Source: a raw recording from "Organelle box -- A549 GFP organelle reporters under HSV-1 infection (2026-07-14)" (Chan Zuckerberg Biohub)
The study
Live A549 human lung adenocarcinoma cells, each well carrying one GFP-tagged organelle marker, are left uninfected or given mCherry-tagged herpes simplex virus 1 (HSV-1) at MOI 3, and imaged on a spinning-disk confocal every 3 hours.

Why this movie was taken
It is one field of many in a systematic collection pairing organelle reporters with infection; nobody chose it for what it shows. This is infected well C4; uninfected wells A4 and B4 are the controls. Four panels show the same field: top left, GFP-tagged MAP1LC3B, a marker for autophagosomes (maximum projection, which may not span the cells' whole depth); top right, label-free phase, one plane; bottom left, the virus's mCherry, which fills infected cells, one plane; bottom right, Hoechst (DNA), one plane. Seven frames, at 0, 3, 6, 9, 12, 15 and 18 h after virus was added; 0.351 µm per pixel. Fluorescence has fixed contrast and gamma 0.7, and the brightest parts can saturate. Bleaching, drift and focus are not corrected. Cells can move, divide or detach unseen between frames.

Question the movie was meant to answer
Do the LC3B reporter's brightness and distribution, cell shape, nuclei and viral signal change over 18 h after adding HSV-1, and if so when and in which cells?

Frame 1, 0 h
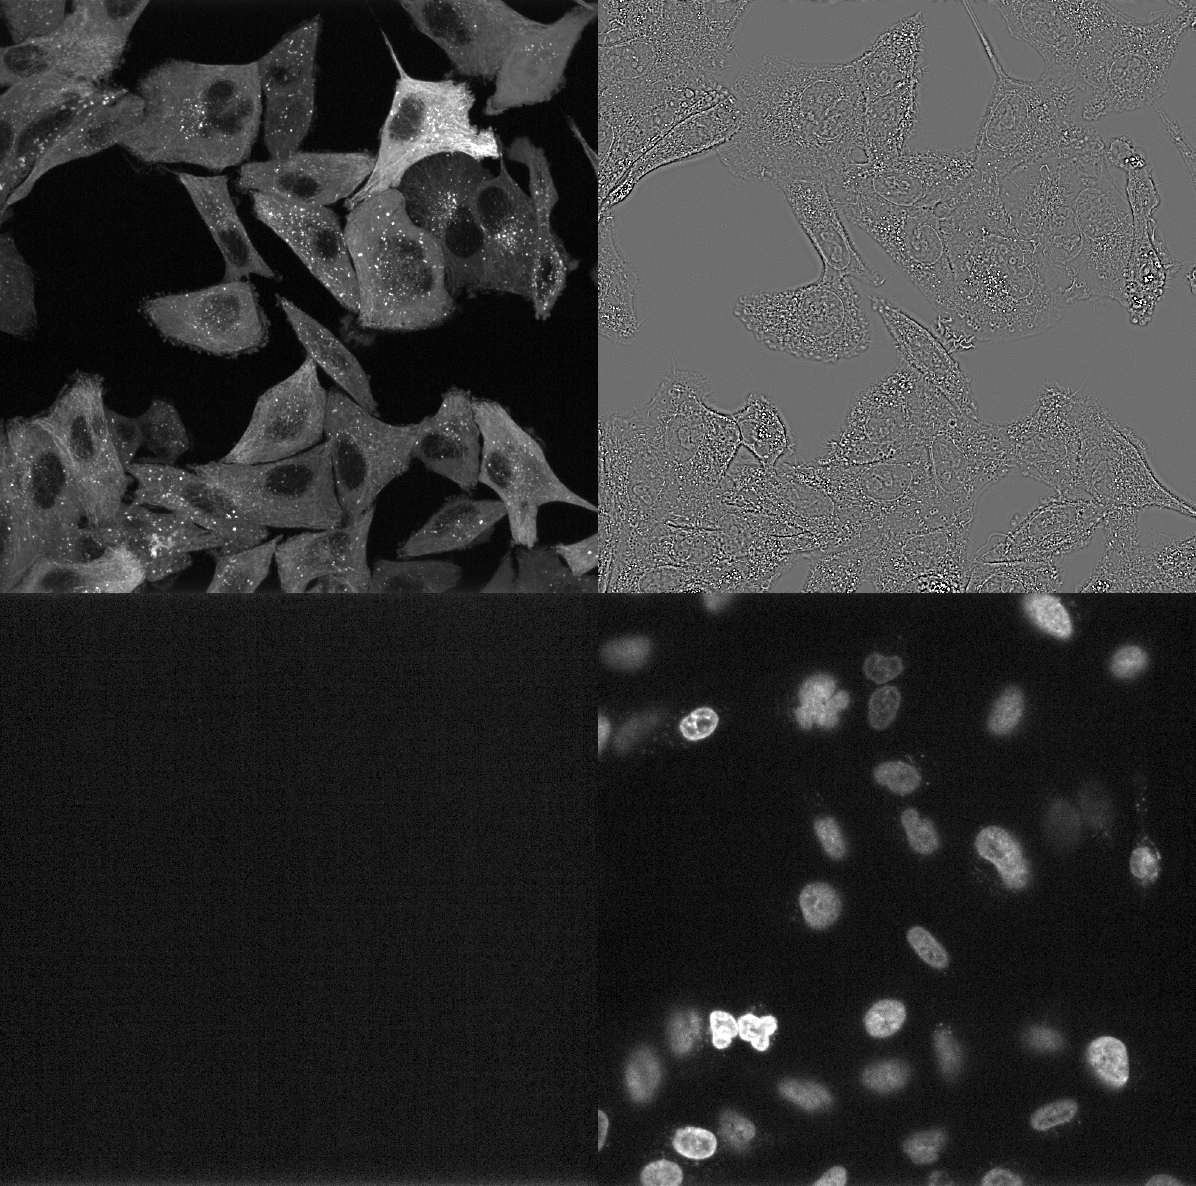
These A549 cells run basal autophagy: cytosolic LC3B-I is lipidated to LC3B-II on forming autophagosomes, which then fuse with lysosomes for degradation. Reporter puncta therefore count vesicles present, not flux, since either more formation or slower clearance would add puncta. HSV-1 delivers its genome to the nucleus and expresses its genes in waves. In other work, stress and PKR signalling promote autophagy, while viral ICP34.5 binds Beclin 1 and Us11 blocks PKR. The experiment asks how that contest looks in single cells; at MOI 3, about 95% should receive virus if infection is random.

At 0 h no cell shows mCherry above background, as expected before viral gene expression. The cells are spread, adherent and subconfluent, with diffuse cytoplasmic LC3B, darker nuclei and scattered, often perinuclear puncta, so some autophagosomes precede infection. Reporter level varies widely: one very bright cell has fibrous texture, perhaps LC3B along microtubules, beside a large dim cell with clustered puncta. Most nuclei are smooth ovals, but one is lobed, and two adjacent small, intensely Hoechst-bright nuclei could be dying or newly divided cells. These differences predate any viral effect, so each cell is best compared with itself.

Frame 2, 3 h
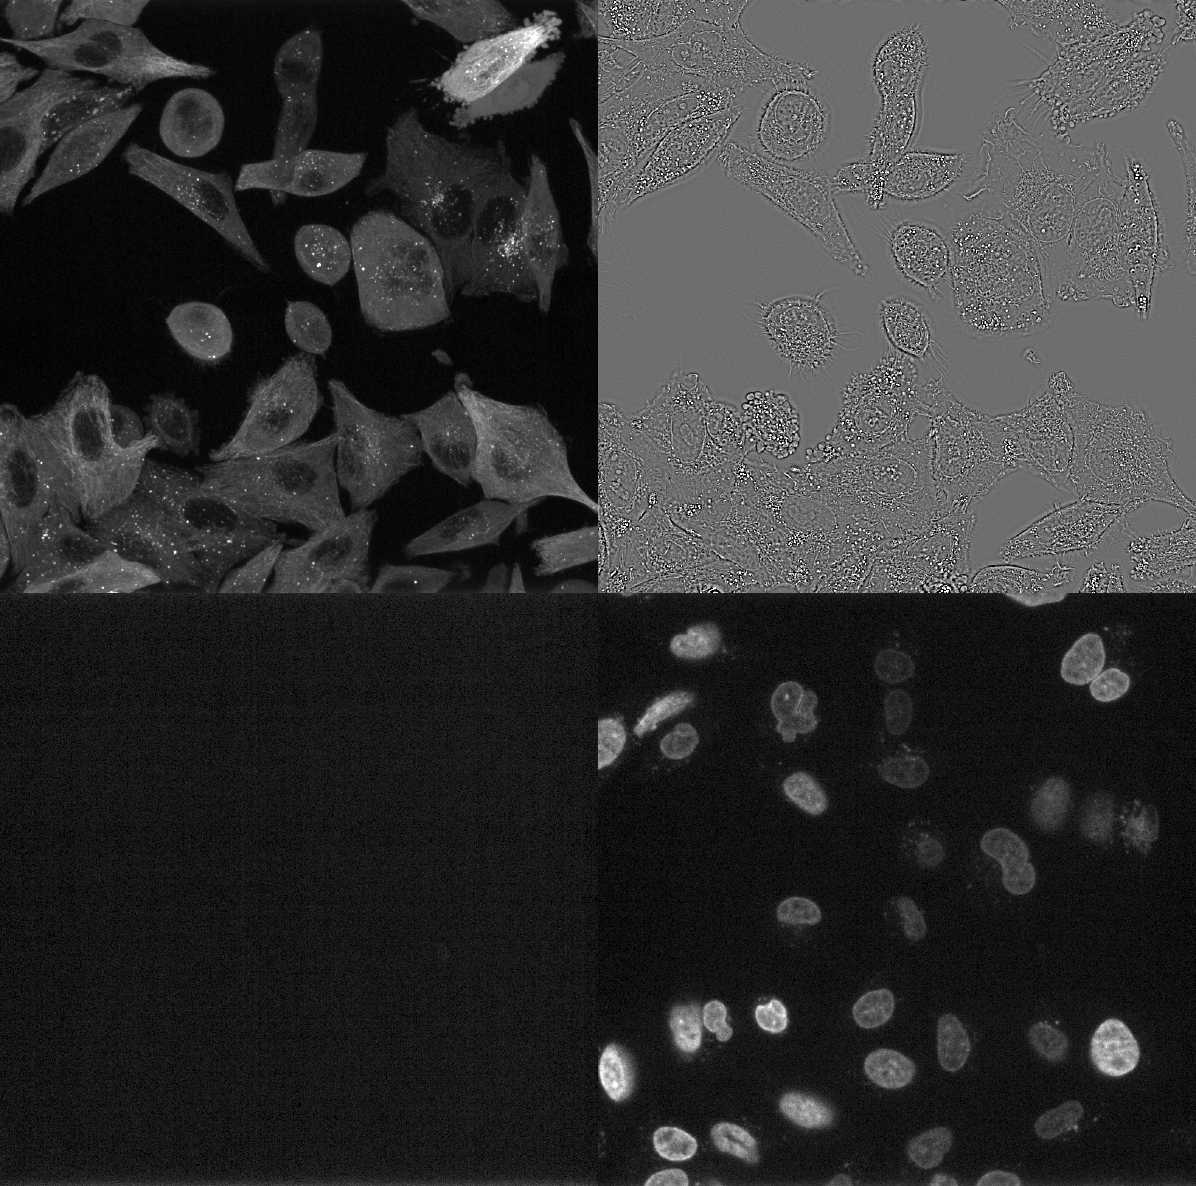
Several cells in the middle of the field have pulled in and rounded, weakening their adhesion before any viral mCherry is detectable. The formerly broad cell with the lobed nucleus is now a disc, and three neighbours below it are compact, two with fine spikes that are probably retraction fibres. Their nuclei show no mitotic condensation, so division is an unlikely cause. Cells here cover less of the field than at 0 h (about 61% falling to 53%), whereas in fields from both uninfected wells they spread further over the same three hours. Virus exposure is therefore the likelier cause: entry or early gene expression can remodel actin and adhesion before a reporter is visible. A difference in handling between wells cannot be excluded.

LC3B puncta become fewer per cell area across the field, including in the large central cell, but two dim neighbours keep tight juxtanuclear clusters, probably where vesicles gather to meet lysosomes. An uninfected field loses puncta similarly, so this early fall is not a viral signature. The rounded cells' even glow partly reflects thickness in projection, not necessarily more LC3B.

The two small bright nuclei have separated and dimmed, favouring decondensing daughters over dying cells, though their irregular shapes leave this open.

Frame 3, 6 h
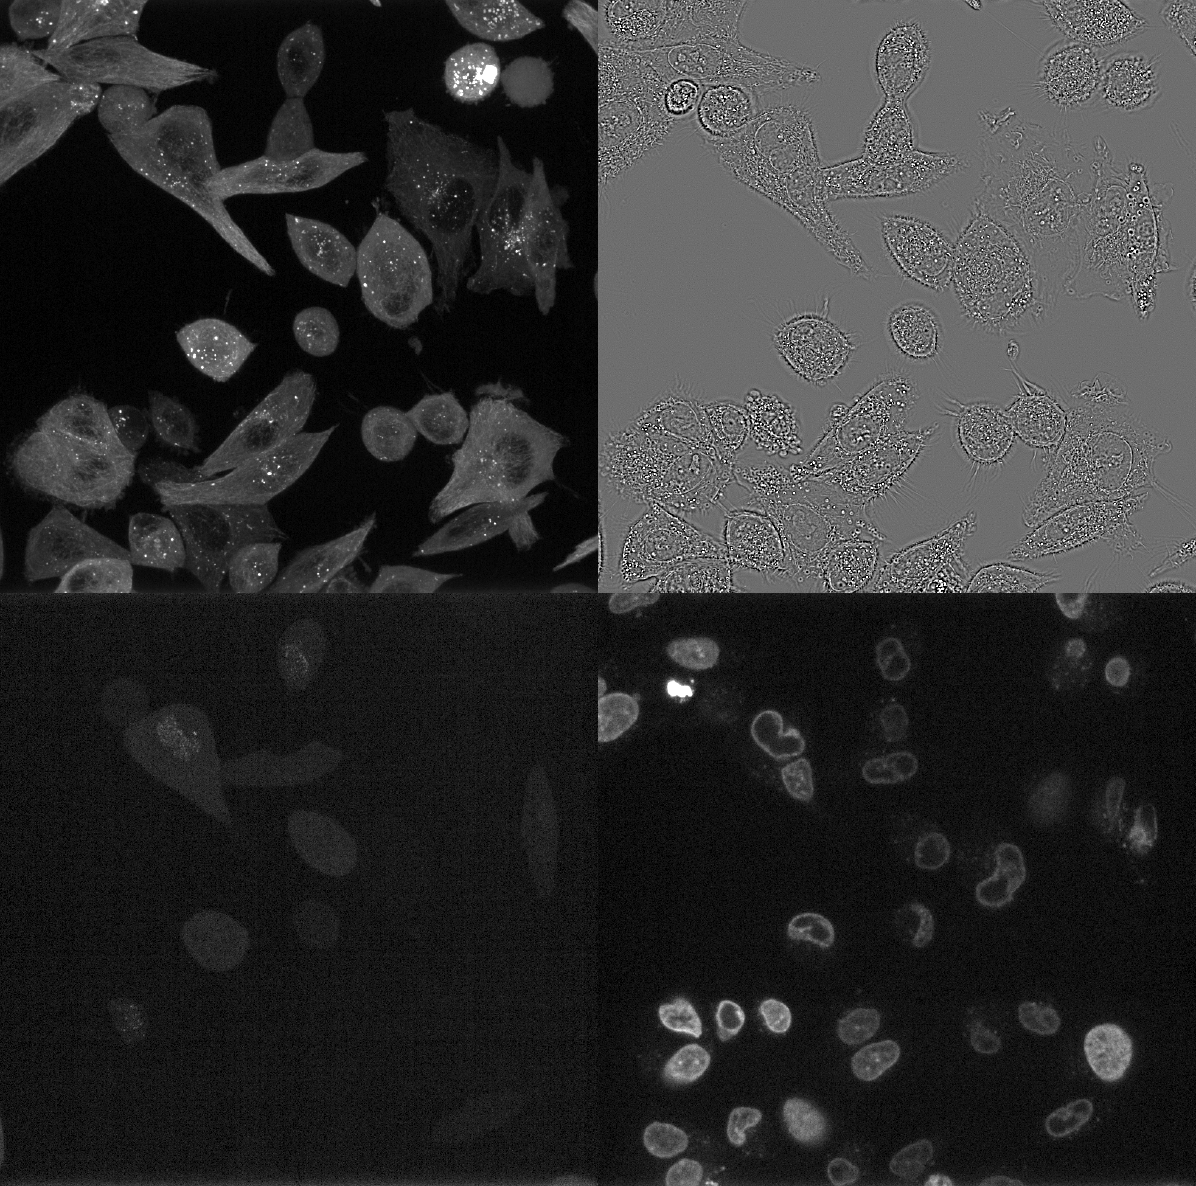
Infection now shows itself: mCherry fills roughly ten cells, while many others remain negative, so viral expression starts unevenly despite MOI 3. All three compact cells noted at 3 h are now positive, strengthening a viral cause for their early rounding. Yet new rounded cells, including the brightest LC3B cell and its neighbour, lack detectable mCherry; they may be early in infection or stressed.

The disc with the lobed nucleus and the spindle cell beneath it now share one outline, in LC3B and in mCherry, around two nuclei. They may have fused, as HSV-1 can make cells do through its entry glycoproteins (PMC8472851), although one cell lying over the other is possible.

In most positive cells Hoechst has retreated to the nuclear rim, leaving dark interiors. Expanding viral replication compartments probably displace host chromatin, as described in other cells (PMC6832731). Three such nuclei also contain mCherry speckles, suggesting tagged product gathers there. The large central cell's nucleus hollows too, while its mCherry is only just above background, so chromatin can move while the reporter is still near its detection limit.

LC3B puncta become more conspicuous in several compact cells, but diffuse signal dominates in others. Vesicles may be accumulating, though rounding concentrates them in projection. One small mCherry-negative cell has intensely condensed, irregular DNA, probably dying.

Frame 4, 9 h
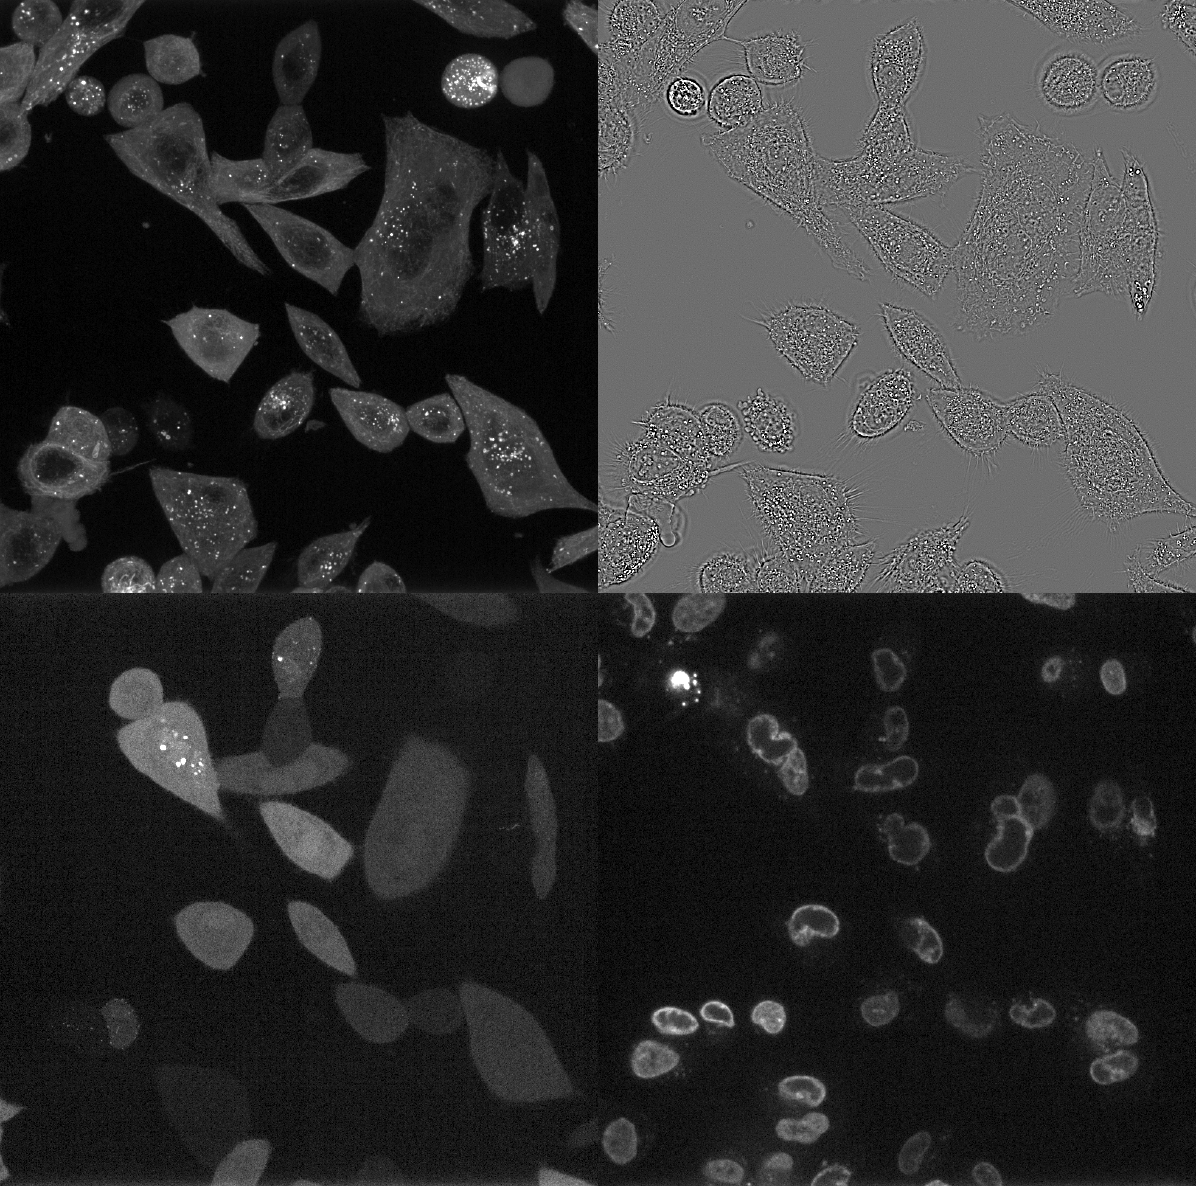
Viral expression is accelerating. mCherry has risen at least tenfold in the brightest early cells and threefold to sixfold in others, and it now fills the large central cell and cells lower in the field. The brightest LC3B cell also becomes faintly positive. In the brightest cluster the fine nuclear speckles have become fewer, larger foci, probably by coalescence; its speckled neighbour also has some near the cell edge.

Infected cells appear to be fusing. The central cell nearly triples in area (about 800 to 2,300 µm²) and now shares one outline and even mCherry with its formerly separate dim neighbour's nucleus. In the lower right, an mCherry-positive spindle cell disappears as the large negative cell above it becomes evenly positive and gains a second, hollow nucleus. Fusion would give the second cell virus and viral product directly; overlap or engulfment is less likely with mCherry so even.

The three small compact cells have partly re-spread even as mCherry rises, so early rounding is reversible during infection.

LC3B diverges: the strongly positive cells that were compact have lost many puncta, while fainter positives lower down have numerous bright ones. Viral autophagy suppression as infection advances would fit, but so would faster clearance. The mCherry-negative cell with condensed DNA has fragmented further, consistent with apoptosis.

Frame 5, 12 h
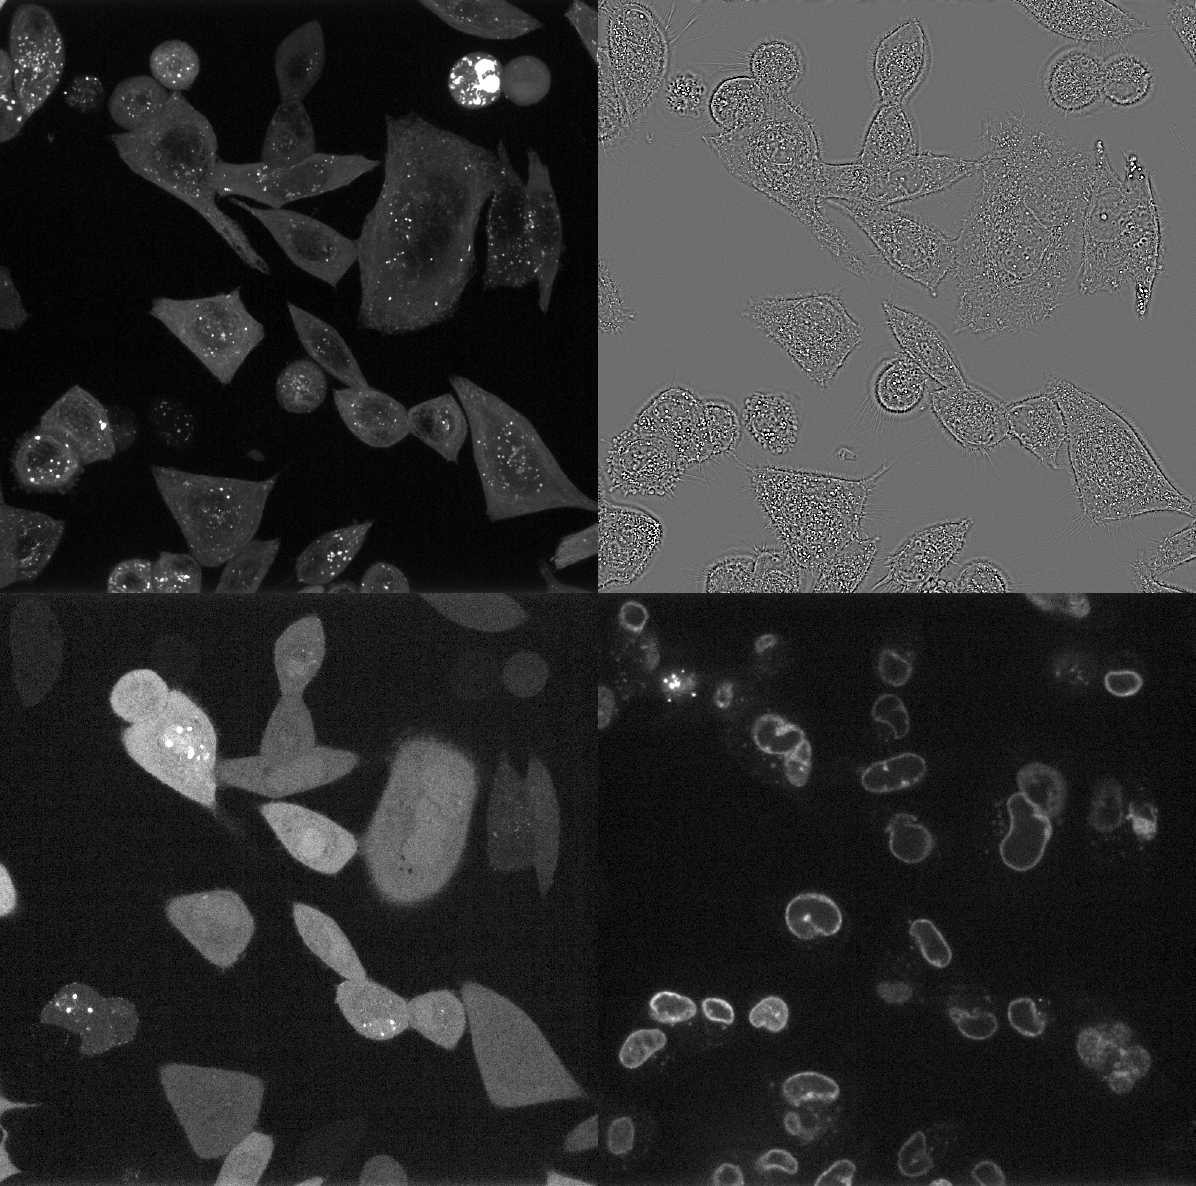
Viral expression is now broad, with late starters catching up. mCherry rises about threefold in the large central cell and in the lower large cell, more in the compact chain, but only about twofold in the earliest bright pair. Faint signal appears in previously negative cells, including the dim cell between the central cell and a spindle cell already positive at 6 h, and the round neighbour of the brightest LC3B cell. Some positive cells now show more mCherry over the nucleus than the cytoplasm. The foci are dynamic: new ones form in a lower cell while most fade in the upper spindle cell, so coalescence alone cannot explain them.

More nuclei become smooth, hollow rims, probably as replication compartments expand. The two nuclei in the lower large cell, brought together between 6 and 9 h, now form a multilobed cluster without a change in cell outline, as nuclei gathering in one shared cytoplasm would.

In the dim cell, the tight LC3B cluster disperses as mCherry appears, perhaps through altered microtubule transport. Yet several positive cells retain or gain perinuclear puncta, weakening my simple suppression idea. The brightest LC3B cell forms large clumps while its mCherry stays faint. Its DNA shows only as scattered specks in this one plane, so its nucleus may be breaking up or simply out of focus in a tall, round cell.

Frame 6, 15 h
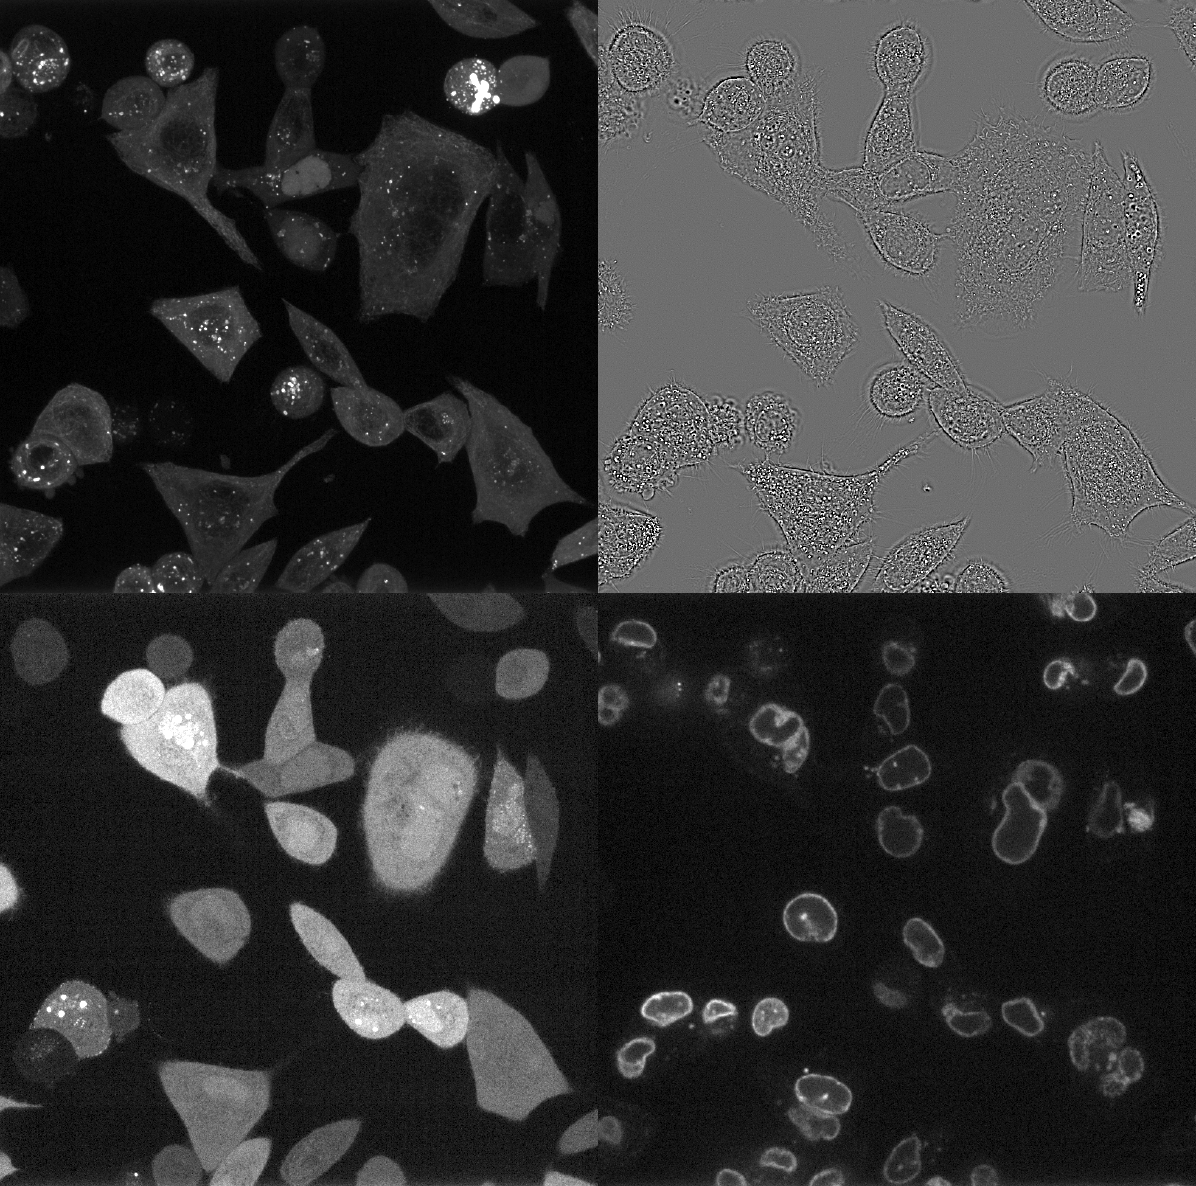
Viral expression keeps climbing in late starters, but several of the first positive cells are levelling off, rising less than a fifth since 12 h. The dim cell beside the central cell jumps about sixfold, with many specks around its nucleus, while its spindle neighbour, positive since 6 h, stays low. In the brightest cell nuclear foci have grown and crowded into one large mass, and a compact cell in the lower chain gains similar foci. If the tagged product is structural, these could be assembly sites.

LC3B shows a new pattern. In the horizontal cell beneath the spindle pair, reporter was dimmer over the nucleus than the cytoplasm at 12 h and is now about four times brighter there; nuclear signal itself more than doubles as cytoplasmic signal falls. The cell below it does the same more weakly. mCherry in the horizontal cell shows no matching nuclear rise, so thickness alone is unlikely; nuclear import or retention of LC3B-I could explain it. A few uninfected cells also have brighter reporter in the nucleus, so the pattern is not unique to infection. Conversely, puncta brighten in a still mCherry-negative round cell, so accumulation does not require detectable viral expression.

The brightest LC3B cell shows a rimmed nucleus again, so its nucleus has not disintegrated despite the heavy clumps.

